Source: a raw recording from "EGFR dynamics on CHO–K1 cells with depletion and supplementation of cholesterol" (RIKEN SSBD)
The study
Short single-molecule TIRF clips of EGFR-GFP in the basal membrane of living CHO-K1 (Chinese hamster ovary) cells, collected to examine how membrane cholesterol affects the receptor's lateral diffusion and clustering. Control and MbCD-depleted cells are shown with and without EGF; cells given cholesterol back after MbCD are shown with EGF only. Each movie is a different field, so they are not before-and-after pairs.

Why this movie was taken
It is one of two listed recordings of the depleted, unstimulated condition: 1 hour of methyl-beta-cyclodextrin (dose unknown), no EGF. Nothing is added during the clip. Single greyscale panel of GFP fluorescence at the membrane facing the glass. A diffraction-limited spot on a cell can be one receptor or several unresolved ones; spots outside cells may be background particles. The field is 55 µm across (0.072 µm per pixel); 100 frames at 30 per second, about 3.3 s (scale and rate as listed by the archive, unconfirmed). No printed clock or scale bar. Each frame is spatially smoothed, with no time averaging or photobleaching correction. Contrast is fixed within this movie and not comparable between movies. Fine grain and faint lines are probably camera noise.

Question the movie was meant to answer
How are EGFR-GFP spots distributed, and how do they move or cluster, in cholesterol-depleted cells without EGF?

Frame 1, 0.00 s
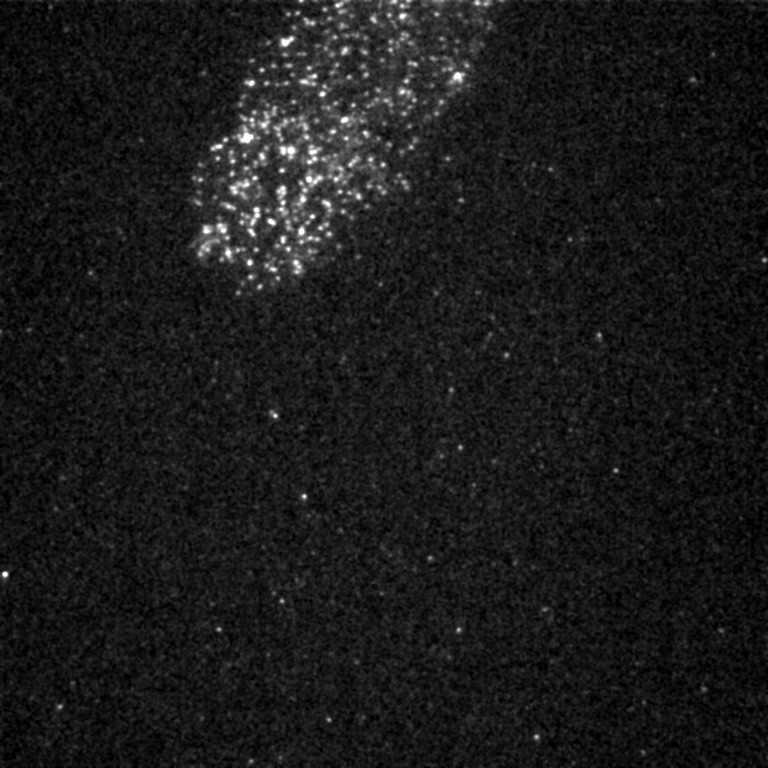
One CHO-K1 cell, entering the field from one side, is presenting EGFR-GFP on the membrane it presses against the glass. TIRF lights only about the first 100-200 nm above the glass, so receptors deeper in the cell or on its upper surface are largely unseen. EGFR is a single-pass receptor tyrosine kinase. In other work, unliganded receptors are mostly monomers with some preformed dimers, diffusing in the plane of the membrane, and EGF shifts them toward active dimers and larger, slower clusters. MbCD extracts cholesterol, which helps set lipid packing and ordered nanodomains, so the clip asks how the resting receptor spreads and moves once that lipid is reduced.

Now, after the hour of depletion, the receptors form hundreds of separate puncta, neither a uniform sheet nor a few large patches. Their intensities vary widely: dim spots could be single receptors, while the brightest, including some at the cell margin, probably hold several unresolved ones. Puncta are brighter toward the free end, where receptor density may be higher or the membrane closer to the glass; short curved streaks at that tip could be a membrane fold. The sparse spots beyond the cell may be particles on the glass. One frame cannot show mobility, nor attribute this clustering to cholesterol loss.

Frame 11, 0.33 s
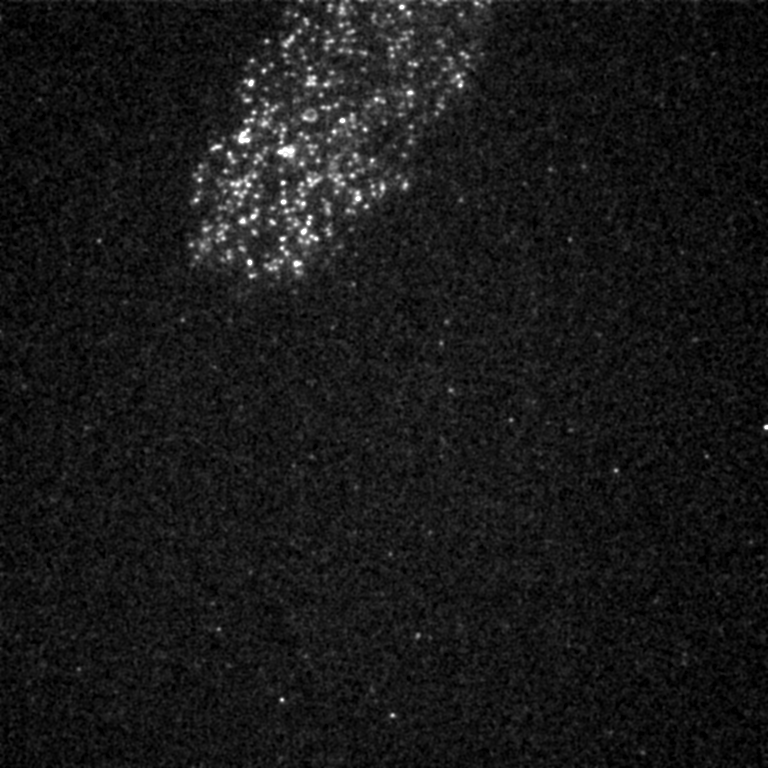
The resting receptors are rearranging within the membrane on a sub-second scale, while the cell's footprint barely changes. About half of the resolved puncta still have a punctum within 0.17 µm of their starting place, where chance would give one in eight, so roughly four in ten are slow or held. The rest have shifted, faded or been replaced, as diffusion predicts, though GFP blinking, height changes and bleaching (mean signal is already down about 10%) also contribute. The holders include bright puncta along both margins, the bright interior assembly, and a second focus about 2.5 µm from it toward the tip. They are probably multi-receptor assemblies, or receptors held by the cortex or in endocytic pits. So cholesterol depletion has not frozen the whole population, but without the control this clip cannot say whether it slowed.

The curved streaks at the tip have broken into separate puncta, so they were more likely crowded, moving receptors than a stable membrane fold. From 0.23 s a faint loop about 0.7 µm across forms in the interior and looks closed now; a vesicle at the membrane, receptors circling a confining patch or a chance arrangement could each give it. Most off-cell spots have been replaced and only a few persist, so many are transient: drifting, blinking or detector noise. Neighbouring receptors are too close for merging to be identified here.

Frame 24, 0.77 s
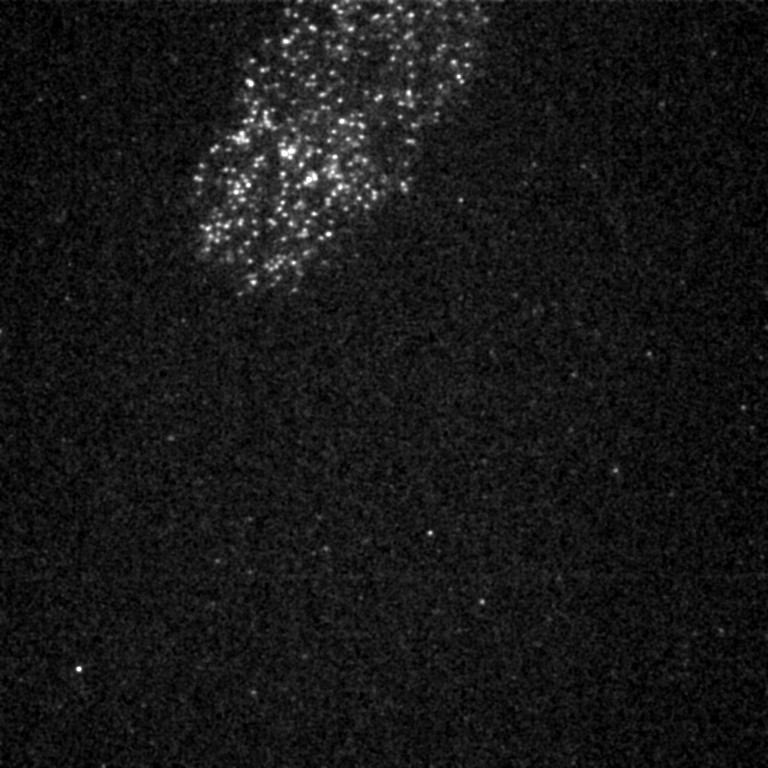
The resting receptors keep rearranging around a few persistent foci. The bright interior assembly and several margin puncta hold their places, although the interior one now looks looser and the large margin one dimmer, so receptors are probably leaving, bleaching or spreading within it. About 2.5 µm away, toward the tip, the second bright focus has not moved since the clip began; neighbouring puncta crowd against it around 0.47 s and again now, so it looks larger at those times. Receptors may be meeting at a held one, but overlap below the resolution limit would look the same, so this is not proof of clustering.

Most dim puncta cannot be matched to earlier ones. In other work EGFR-eGFP in CHO cells diffuses at about 0.1 µm²/s (PMC6650801), which would carry a receptor about 0.4 µm in this time, close to the spacing here. A few puncta lie about 1 µm farther out at the tip than at 0.33 s, but puncta also lay there at 0.00 s, so receptors have re-entered membrane that was already present and the cell has not advanced.

Several off-cell spots stay fixed while brightening or dimming, so some that seemed replaced earlier were probably blinking particles or camera pixels.

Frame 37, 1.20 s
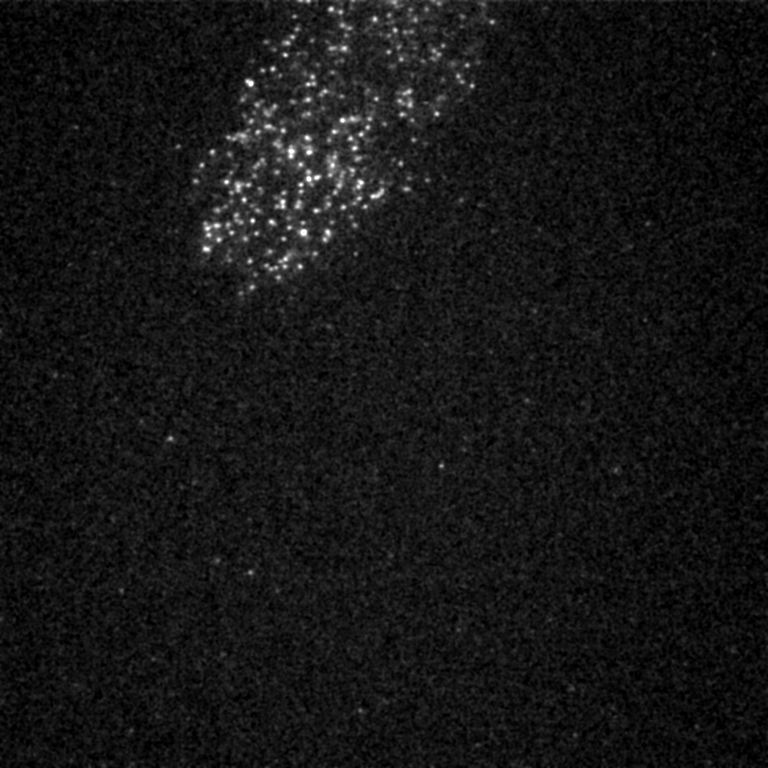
The resting receptors still gather at a few small foci, and these have different lifetimes. About 4 µm toward the tip from the long-held focus, two existing puncta draw together: they form an elongated spot by 0.83 s, and from about 1.00 s one compact bright spot that stays put. A hold of 0.2 s or more fits receptors confined together, by cortical actin, a coated pit or preformed dimers, though chance overlap or an approach to the glass remains possible.

The long-held focus has lost some of the neighbours crowding it, but its core has not moved or faded appreciably, so the crowd was temporary and the receptor or assembly at its centre is not. The older interior assembly has also opened up but keeps its place, and one margin punctum barely changes. Elsewhere the dim puncta keep turning over within an unchanged footprint.

The cell's mean signal is now down about 30%, most simply by GFP bleaching, so loss of a dim punctum is weak evidence that a receptor moved. The brightest off-cell spot fades out by about 1.00 s, as a bleaching or detaching particle would. Cholesterol's role still cannot be judged here.

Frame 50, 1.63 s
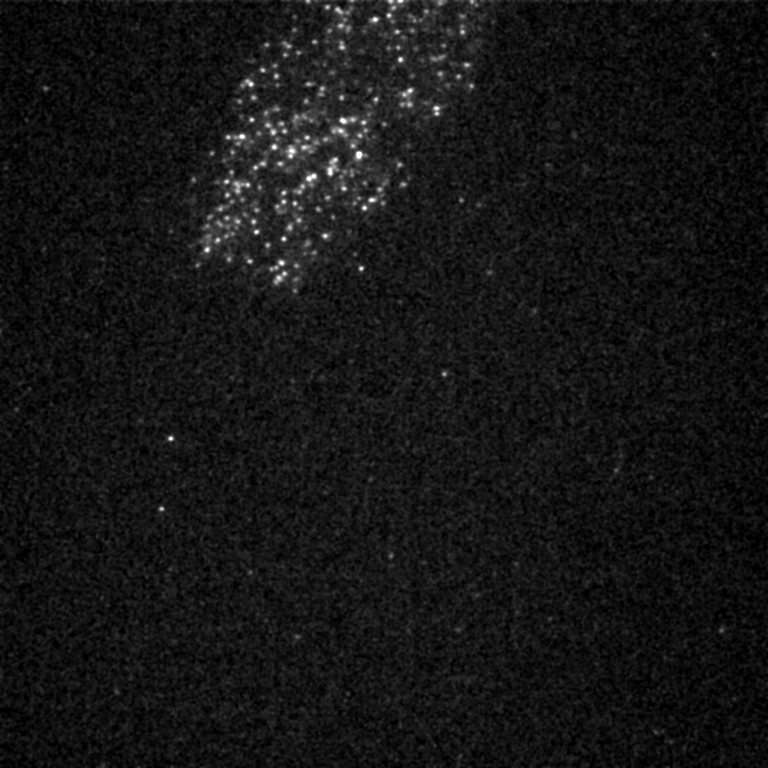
The resting receptors keep gathering and dispersing on a scale of tenths of a second, so the compact focus from the last note was a brief hold rather than a stable cluster: it has dimmed by 1.27 s and is gone by 1.33 s. Dispersal, bleaching or lifting from the glass could each end it.

About 4 µm deeper in the cell, the long-held focus is still in its original place. It looks like one bright spot from 1.33 to about 1.50 s, and now resolves into two puncta about 0.4 µm apart, so a second receptor or small group is probably moving in and out of view beside a fixed one. They may share a membrane compartment, though overlap would look identical. Another bright focus nearby, present by 1.57 s, is too new to judge.

At the free end, several puncta crowd into a small group from about 1.40 s, while the outermost ones beside it vanish. Receptor exchange probably explains this better than cell retraction, because the rest of the margin holds. A bright spot just outside the cell appears at 1.50 s and stays fixed, as a blinking or newly stuck particle would.

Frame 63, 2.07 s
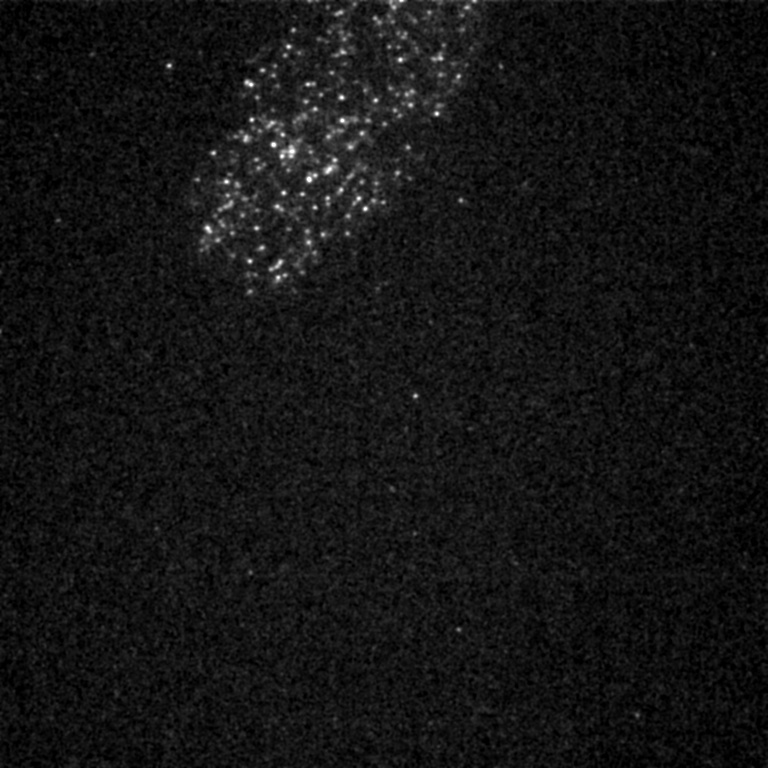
The resting receptors show two contrasting behaviours at neighbouring sites: some holds end in under a second, others have lasted the whole clip so far. The bright focus that was too new to judge stays put to 1.70 s but is gone by 1.77 s, so it was another brief hold, ended by dispersal or bleaching.

About 4 µm away, the long-held focus has now stayed within about 0.1 µm of one place for 2 s, with a dimmer partner still beside it. In other work, tracked EGFR switches reversibly between free, confined and immobile states, the immobile ones lasting about a second on average (PMC4648588), so such a hold is long but not extraordinary. About 2.5 µm from it, the interior assembly, in place since the first frame, looks compact from 1.77 to 2.00 s, then opens into several puncta without leaving its site. A region that keeps receptors while its contents rearrange would suit a cortical actin compartment or a coated pit, but neither is labelled.

The crowded group at the tip persists too. An outer punctum beside it vanishes by 1.93 s while another appears about 3 µm along the edge, again favouring receptor exchange over retraction. The spot just outside the cell fades by 1.77 s, so its fixed phase was short.

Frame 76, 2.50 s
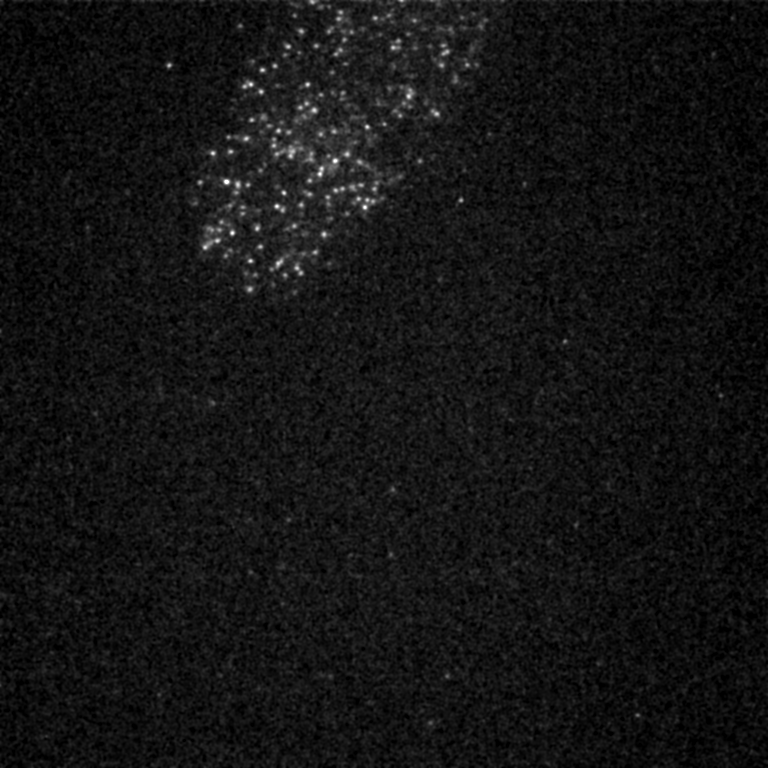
The resting receptors lose their steadiest single focus, while a few other sites keep theirs. The focus that had held still since the start drops nearly to its surroundings between 2.17 and 2.20 s, within one frame, while the partner beside it remains. So abrupt a loss fits GFP bleaching or a dark state, or sudden release. A dimmer punctum stands at the same place from about 2.27 s, so the site may hold other receptors or may have been refilled.

The interior group stays recognisable and looks tight again from 2.27 s, so its opening at 2.07 s was not dispersal. It is dimmer and looser only now, too recent to tell departure from bleaching.

Toward one margin, about 2 µm inside the edge, one punctum holds its place throughout, with an equally persistent neighbour 0.8 µm away whose brightness fluctuates; a third joins the row at 2.40 s. On the opposite edge, another punctum stays fixed until 2.27 s and disappears by 2.37 s, a further brief hold, while an older margin punctum remains.

The tip group persists but is dimmer now, and the outline holds. Immobile and mobile receptors thus coexist after depletion without EGF; whether cholesterol loss changed their proportions needs the control.

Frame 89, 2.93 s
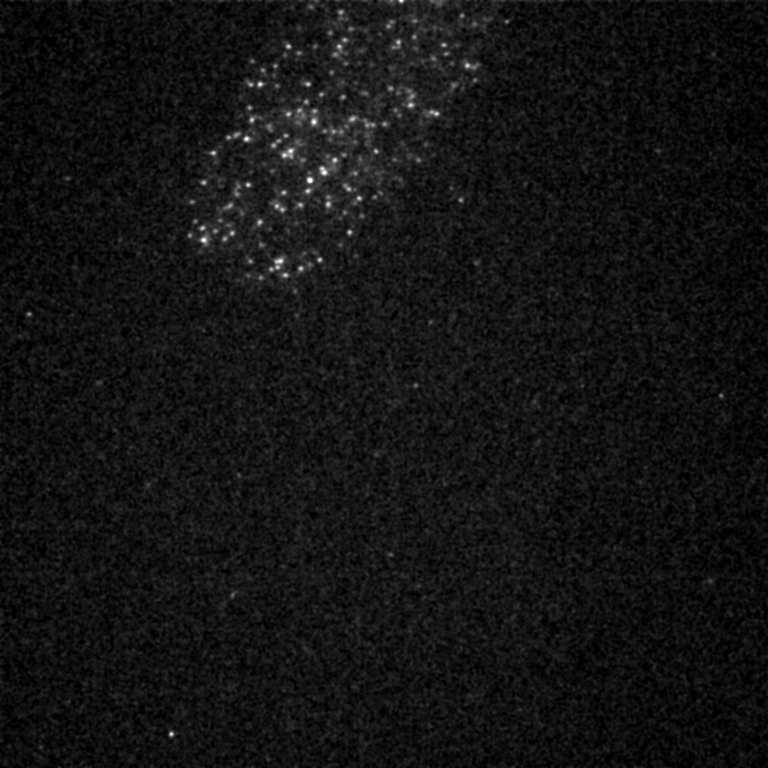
The resting receptors keep returning to the same few places, while one stretch of membrane has lost most of its own. The interior group that looked loose at 2.50 s is bright and tight again by 2.57 s, partly separates around 2.73 s, tightens by 2.80 s and is dimmer now. That recovery argues against lasting departure or bleaching as the cause of the earlier dimming. Receptor crowding within a confining patch, GFP blinking or small height changes could produce it. The tip group likewise brightens after 2.50 s and keeps its place.

Between these two groups, a patch about 3.6 µm across just behind the tip is now nearly empty: it held about 14 puncta at the start and holds about 3 now, against a fall to roughly 60% for the whole cell. Membrane lifting from the glass, bleaching of receptors that are not replaced, or receptors moving to the rim could each empty it.

The punctum about 2 µm inside one margin stays put until about 2.73 s but is gone by 2.80 s, so even long holds can end, by release, bleaching or internalisation. The site that lost its long-held focus at 2.20 s is bright again now, about 2.5 µm from the interior group, as a blinking assembly or a refilled trap would be.

Some off-cell spots flash in only one sampled frame, so a brief flash on the cell is weak evidence of clustering. The overall footprint holds.

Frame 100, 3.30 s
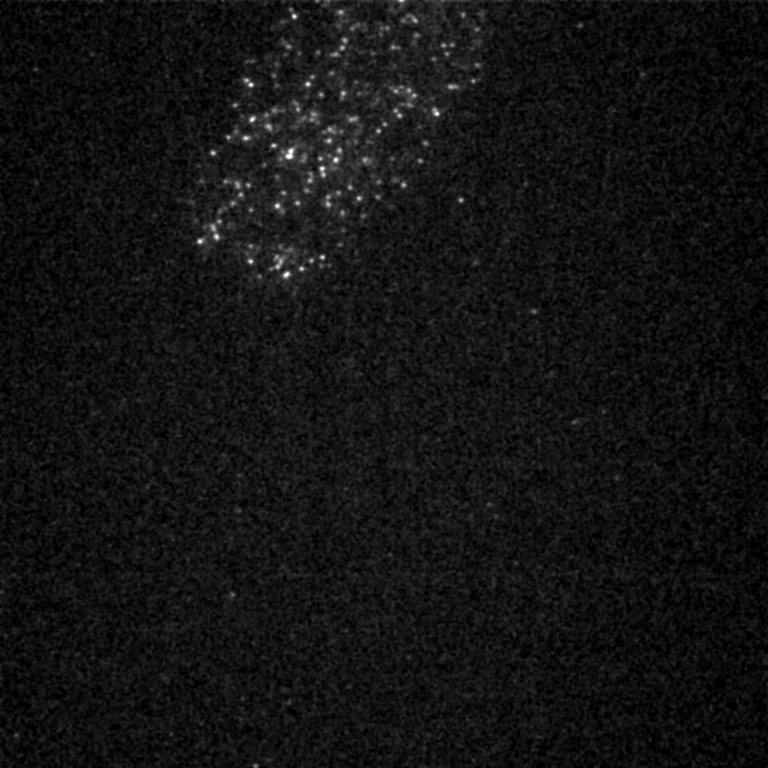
The resting receptors end the clip as they began, as many separate puncta exchanging around a few favoured sites, now fewer and dimmer and with no progressive build-up into larger clusters. The interior group tightens and brightens from 3.00 to 3.17 s, loosens at 3.23 s, then brightens again, so its site still outlasts its arrangement. A confining patch with mobile contents remains plausible, though blinking is not excluded.

About 2.5 µm away, the reoccupied focus flickers without moving, nearly fading at 3.07 s and recovering one frame later, as a blinking receptor or repeated visits to one trap would look. Along the edge near the tip, one punctum that had stood since about 2.70 s brightens at 3.07 s and is gone by 3.13 s, while the tip group persists with a bright outer punctum. The patch behind the tip stays nearly empty, so the remaining puncta outline it as a rim.

Depleted, unstimulated cells thus retain both brief and longer holds. Cluster sizes and cholesterol's contribution need the control and more cells.

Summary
EGFR-GFP diffuses in the basal membrane of one depleted, unstimulated CHO-K1 cell and is seen as separate puncta where receptors lie close to the glass. At 0.00 s there are about 300 or more, denser toward the free end. By 0.33 s roughly four in ten are still in place beyond what chance gives; the rest have moved, faded or been replaced. Holds have very different lifetimes. One interior focus stays within about 0.1 µm from 0.00 to 2.17 s, loses most of its signal within one frame at 2.20 s, and is bright again at the same place by 2.93 s. Two puncta nearer the tip draw into one compact spot at about 1.00 s that is gone by 1.33 s. The interior group loosens and tightens repeatedly but keeps its site throughout, as do a margin punctum and, from about 1.40 s, the tip group. A patch just behind the tip empties to about a quarter of its puncta by 2.93 s. The footprint barely changes. Mean signal falls to about 46% by 3.30 s, most simply from GFP bleaching: the control and second depleted fields lose a similar fifth or more in their first second. No larger clusters build up.

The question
The movie answers partly. Distribution is clear: receptors form many discrete puncta of unequal brightness, with no large patches (0.00 and 3.30 s). Movement is mixed: in the first second about a third of the puncta that can be followed for a quarter of a second are effectively immobile (below 0.01 µm²/s), the fastest quarter exceed about 0.08 µm²/s, and the mean is about 0.05 µm²/s, weighted toward slow receptors because fast ones are lost. About twenty puncta hold still for 2 s or more. The same analysis gives about 0.07 µm²/s in the second depleted field and 0.08-0.10 in two control cells, with a similar immobile third in the control. Depletion may therefore slow the mobile receptors, but the two depleted fields differ as much as depleted from control, so so few cells cannot decide it. In another study, depletion reduced the fast unliganded EGFR population in MCF-12A cells (PMC4919887). Clustering is unresolved, because crowding, overlap, blinking and true association look alike; depletion is reported to raise EGFR oligomerisation in CHO cells (cited in PMC6650801), but nothing here shows it.

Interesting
1. The interior site loosens and recovers (2.07, 2.50, 3.30 s). It may be a confining patch, such as an actin compartment or coated pit, with mobile receptors inside. Confidence is moderate for the site, low for its identity. Test with two-colour TIRF of clathrin or actin, with latrunculin, and with fixed cells as a blinking control.

2. The focus held to 2.17 s vanishes in one frame, then its site is reoccupied (2.20-2.93 s). An assembly with blinking or bleaching GFP and a trap that captures new receptors both fit. Confidence is moderate for the hold, low for the cause. Test with photostable sparse labels, step-size analysis, and dwell sites mapped against randomised tracks.

3. The free end as a whole fades no faster than the rest of the cell (both to a little under half), but the patch behind the tip falls to about a quarter while the tip rim keeps more than half of its signal (0.00 versus 3.30 s). The membrane may lift there, or bleached receptors may be replaced slowly. Confidence is moderate for the loss, low for the cause, since one patch was picked out of one cell. Test with a membrane dye reporting height and with lower laser power.

